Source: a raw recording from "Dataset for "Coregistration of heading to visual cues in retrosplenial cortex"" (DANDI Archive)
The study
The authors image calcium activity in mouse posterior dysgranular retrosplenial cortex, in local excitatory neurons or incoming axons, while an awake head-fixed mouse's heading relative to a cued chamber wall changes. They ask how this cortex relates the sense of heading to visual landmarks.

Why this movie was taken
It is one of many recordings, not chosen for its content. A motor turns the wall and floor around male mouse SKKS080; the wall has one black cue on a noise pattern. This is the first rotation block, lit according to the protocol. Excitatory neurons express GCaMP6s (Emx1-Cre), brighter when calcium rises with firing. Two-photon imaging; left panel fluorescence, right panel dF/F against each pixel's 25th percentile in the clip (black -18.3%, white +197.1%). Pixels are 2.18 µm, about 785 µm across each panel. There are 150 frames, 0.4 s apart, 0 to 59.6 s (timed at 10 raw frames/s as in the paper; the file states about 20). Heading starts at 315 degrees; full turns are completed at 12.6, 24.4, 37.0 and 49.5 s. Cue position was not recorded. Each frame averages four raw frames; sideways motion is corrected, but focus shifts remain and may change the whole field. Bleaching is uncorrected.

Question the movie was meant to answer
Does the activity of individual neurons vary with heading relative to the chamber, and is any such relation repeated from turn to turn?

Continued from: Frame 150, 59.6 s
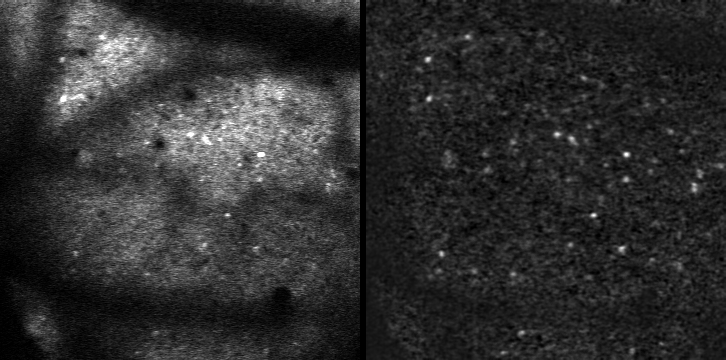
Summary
Excitatory neurons in posterior dysgranular retrosplenial cortex fire in sparse, changing sets while the wall and floor turn around the fixed head. Other work shows that retrosplenial cortex receives visual cortical and anterior thalamic input [PMC13181125]; here GCaMP6s reports only the resulting firing, with lag. Activity passes between cells, often near neighbours: in the left mid-field row by 4.4 s, in a central pair recruited stepwise at 56.8 to 57.2 s, and between two cells about 55 µm apart at 58.8 to 59.2 s. Shared waves overlie these handovers: neuropil rises by roughly a tenth across the whole field and many cells join, at about 3, 11.6, 20.4, 22.8, 28.0, 31.6 and 57.6 s. They fall at unrelated headings, so running, arousal or focus probably drives them. The first is by far the largest, with nearly 100 bright cells at 3.2 s; later frames usually hold 5 to 30, a decline that bleaching, focus or falling arousal could cause. Some cells burst more than once per turn, and others stay active across more than 110 degrees. Four turns finish and a fifth is cut short.

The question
Yes for activity changing with heading, and weakly yes for repetition. Because the field stays registered to within a pixel, cells can be matched by position. Among about 420 clearly active cells, 49 repeat their turn profile better than expected at the 5% level, where about 21 would by chance, and the population's repeat is stronger than nearly all arbitrary realignments of the turns (p about 0.002). No single cell passes a correction for testing so many. The best candidates lie at about 200 to 310 degrees: a right-side cell at 11.2, 22.0, 36.0, 47.6 and 59.6 s, an island cell at 10.4, 21.2, 34.4, 45.6 and 59.6 s, and a second right-side cell at 22.8, 36.0 and 48.4 s. Others fire near 20 to 65 degrees in turns one, three and five but hardly in turn two. Many cells do not repeat: the central dim-tissue cell failed its prediction near 52.5 s, and island activity near 315 degrees came from different neurons. Two other recordings, one from the same mouse, repeat more strongly (70 of 353 and 57 of 258 cells at the 5% level). Turning is steady, so heading cannot be separated from a 12.4 s rhythm.

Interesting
1. Neurons around the small void are active together at 10.4 to 11.2 s and again at 27.2 to 29.6 s, at headings over 100 degrees apart, with some members in common, and both times under a shared wave. They may share input that is not tied to heading. Confidence is low to moderate; test with pairwise correlations after removing heading, running and population activity, with focus tracked.

2. The shared waves may gate heading responses: cells that fire near 30 degrees in turn one and at 27.6 s, both during waves, are weak at that heading in turn two, when neuropil was falling. Behavioural state may scale visual drive. Confidence is low, since focus may contribute; test by recording running, pupil and a structural marker, then comparing dark and lit turns.

3. Close neighbours take turns firing, and once shared activity is removed, cells 30 to 60 µm apart are no more alike than cells several hundred micrometres apart, so differently driven cells are probably intermixed. Confidence is moderate for the mixing and low for fixed preferences; test by matching cells over many turns in both directions and relating tuning difference to distance.

